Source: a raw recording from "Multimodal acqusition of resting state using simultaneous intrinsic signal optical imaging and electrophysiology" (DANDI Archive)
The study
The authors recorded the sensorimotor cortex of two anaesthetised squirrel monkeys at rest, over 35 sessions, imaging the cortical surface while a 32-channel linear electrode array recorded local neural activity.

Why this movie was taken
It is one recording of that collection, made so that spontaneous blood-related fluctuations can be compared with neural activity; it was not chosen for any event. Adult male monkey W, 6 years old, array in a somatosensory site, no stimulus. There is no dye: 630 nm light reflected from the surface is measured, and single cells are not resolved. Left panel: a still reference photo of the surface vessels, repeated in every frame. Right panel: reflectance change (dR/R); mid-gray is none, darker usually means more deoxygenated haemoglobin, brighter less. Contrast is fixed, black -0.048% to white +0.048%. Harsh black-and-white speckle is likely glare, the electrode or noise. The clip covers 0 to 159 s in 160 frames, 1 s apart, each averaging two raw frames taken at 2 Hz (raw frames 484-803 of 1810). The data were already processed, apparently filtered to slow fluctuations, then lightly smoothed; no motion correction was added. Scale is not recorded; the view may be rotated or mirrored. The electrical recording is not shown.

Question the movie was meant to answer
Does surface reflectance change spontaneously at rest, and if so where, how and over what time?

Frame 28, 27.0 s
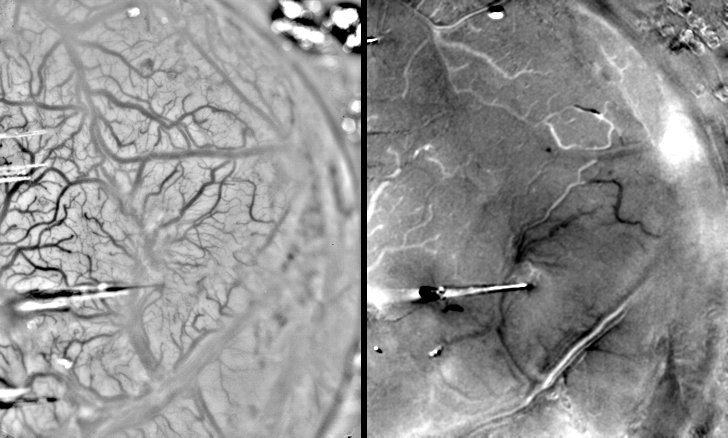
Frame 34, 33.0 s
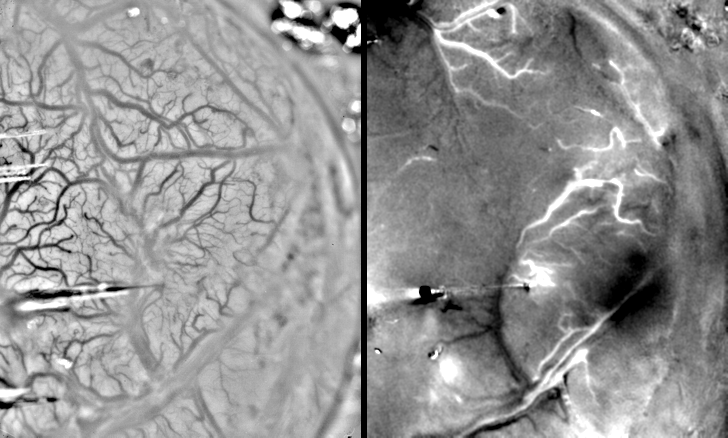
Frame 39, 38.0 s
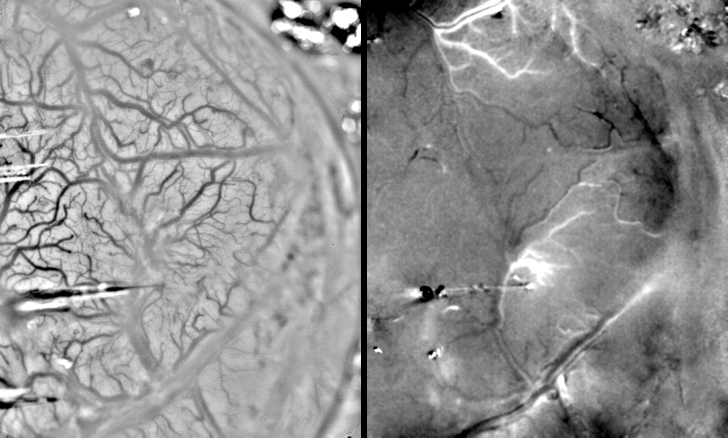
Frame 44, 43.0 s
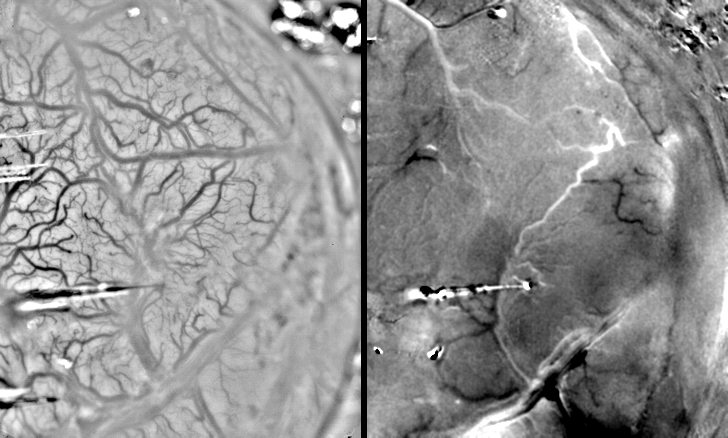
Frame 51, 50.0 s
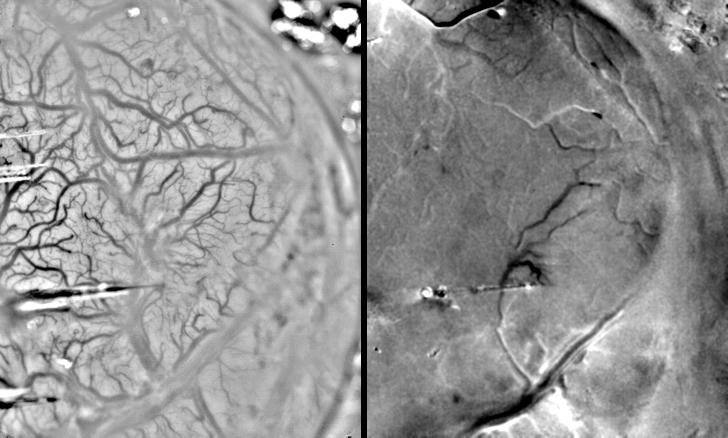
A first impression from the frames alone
Blood phases may be layered coaxially in the trunk: axial core from upstream, outer sheath from side tributaries. Seen: at 27 s the trunk has a bright core with dark flanks continuous with dark side tributaries. The notes record this core widening until the vessel is bright by about 31-33 s, and a bright thread at 150 s running down inside the still-dark vessel and filling it by 153 s. This differs from the side-by-side streams in the connecting vessel. Established: low-Reynolds-number flow mixes poorly, the centreline moves fastest, and side branches deliver blood along the wall. Inference: the core may report the distant bed and the sheath the local tributaries, so colour across one vein could be decoded into several beds. Core-first replacement would also explain why arrival times in the trunk look inconsistent when it is treated as one column.

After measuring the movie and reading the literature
Side-branch blood may hug one vein wall
In one surface vein of a resting monkey, seen in two recordings, the edge on the side where a branch joins follows that branch's colour for a short way, as if the two bloods had not mixed, but a sleeve of branch blood all round a central core was not established.

Blood from several patches of cortex meets in a surface vein. The first reader proposed nested layers: distant blood in the core, side-branch blood in a sheath. I could test one junction of one vein, in two recordings of one monkey.

The appearance is real but brief. I straightened the trunk and measured brightness across it. At frames 24-29 the vein below its junction has a bright core with flanks darker than core and tissue (frame 26: axis 137, flanks 90 and 76, tissue about 100), and the bright part then widens. Across segments this pattern is met in at most 8 of 160 frames, and in none of 160 in the second movie. The 151-153 s thread also widens, but dark tissue on one side hides any second flank.

Do flanks report tributaries? One does. After removing axis, adjacent tissue and, in the main movie, motion, the flank on the tributary's side follows tributary minus upstream in 4 of 4 near-junction tests (0.81 and 0.64; 0.76 and 0.72), above every circular-shift surrogate. Above the junction it is null in both movies (0.02, 0.19); the opposite flank near the junction is null in 4 of 4.

Several results limit this. I chose that test after two simpler ones failed their upstream control or did not replicate. Further downstream only 1 of 4 tests passes the 95% level, and there the opposite flank is negative, -0.42. Before the axis is removed, the opposite flank also correlates with the tributary (0.50, 0.56), so the tributary's blood is biased to one side, not confined to it.

Core-first replacement is not established. Mean edge lags are fractions of a second and do not grow downstream, no delayed-copy term appears, and in some transitions one edge leads while the other lags. Blur of axis and tissue explains most flank variance.

Motion contributes, since fluctuations are about 0.05% and odd flank signal correlates with estimated shift. Calibre change remains a serious explanation of the symmetric flanks. Widefield projection cannot separate side-by-side, stacked or wrapped streams; averaging and filtering blur timing but treat both sides alike. The lower vein shows parallel light and dark stripes, which I did not measure.

Unmixed laminar columns in veins are known, nearest in episcleral veins (PMC6876656). The dataset record mentions nothing similar; a limited open-literature search found no cortical case.

Seen: a one-sided tributary signal starting at this junction. Inferred: unmixed blood. Not supported as a general arrangement: the coaxial core and sheath. Other junctions, raw-rate data, a second wavelength and depth-resolved flow remain untested.

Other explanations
1. Coaxial core and all-round sheath (first reader): about 10% as the general arrangement, about 35% for the 24-29 s episode. For: two dark flanks with bright core there, absent above the junction; - flank partial r 0.50 with the tributary. A projected sheath would also cover the axis, so the strong tributary signal on the axis (0.85) does not exclude it. Against: at most 8 of 160 frames, 0 of 160 in the second movie; the tributary-specific residual is one-sided near the junction.
2. Core-first replacement by a parabolic velocity profile: about 15% as a visible contributor. For: small mean edge lag. Against: lag does not grow downstream, even residual is unrelated to the axis time-derivative (r -0.11 to 0.15), signs vary between transitions.
3. Image shift: about 10% as main cause, some contribution certain. For: odd flank signal correlates 0.56-0.77 with the x-shift estimate; at 0.05% contrast tiny shifts matter. Against: estimated shift explains 3-9% of tile variance; main-movie effect survives motion regressors and starts at the junction. Motion was not regressed in the second movie.
4. Venous calibre change: about 20% as contributor to the two-sided flanks. For: symmetric dark flanks are its expected sign, and even residuals correlate between segments, including 0.33-0.50 with the segment above the junction. Against: does not predict one-sided tributary tracking. Not separable at one wavelength.
5. Optical blur mixing vein with tissue: explains most flank variance (R2 0.76-0.94) and probably much of the narrow core and its widening (about 60% as contributor), but not the one-sided residual.
6. A separate unresolved venule, or tissue drained by the tributary, beside the trunk: about 15%; same-side tissue at 8-12 px was regressed, but nothing closer or deeper can be excluded.

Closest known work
Nearest, PMC6876656 (opened, passages read): haemoglobin video imaging of human episcleral veins; aqueous centralises within a laminar venous column in every vein regardless of point of entry. Same: optically visible unmixed core and surround in a vein. Differs: clear fluid against blood, eye not cortex; there the entering fluid goes to the centre, here the tributary is biased to its own wall. What is left as new is only the setting: spontaneous reflectance (presumed oxygenation) differences in a resting cortical vein, at one junction.
PMC9464201 (opened, passages): states aqueous outflow was visualised in the 1940s as clear central laminar flow in the episcleral vein, and measures its width.
PMC11931294 (opened, passages): optical imaging of mouse pial and draining veins; haemoglobin per vessel region, no within-vein streams in the passages read.
Recalled, not opened: laminar filling of retinal veins in fluorescein angiography, where tributary dye hugs the wall; searches 24 and 32 found no open paper to verify it. Searches 22, 23, 28, 29, 31 and 33 found no report of oxygenation streams within resting cortical veins.

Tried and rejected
Odd-component (+ minus - flank) correlation with tributary minus upstream: high below the junction (0.83, 0.74) but also above it (0.71; second movie 0.45 above, 0.56 and 0.44 below), so rejected as non-specific.
Two-source weights: tributary shifted to its own side (asymmetry 0.44) but the pre-junction control was also non-zero (0.28), and all rec_16217862 intervals included zero. Replaced, after seeing this, by the axis- and tissue-removed residual test, whose pre-junction control is null.
Axial arrival times: segments below the junction lead the upstream part by up to about 0.6 s, so they give no simple transit speed and do not independently show flow direction; tributary input is my inference.
Edge lag as a velocity profile: no consistent derivative term.
Frames 49-50 do not fit cleanly: upstream and tributary were near mid-gray (109-152) but at frame 50 axis and - flank were darkest (70, 85), so other inputs exist.

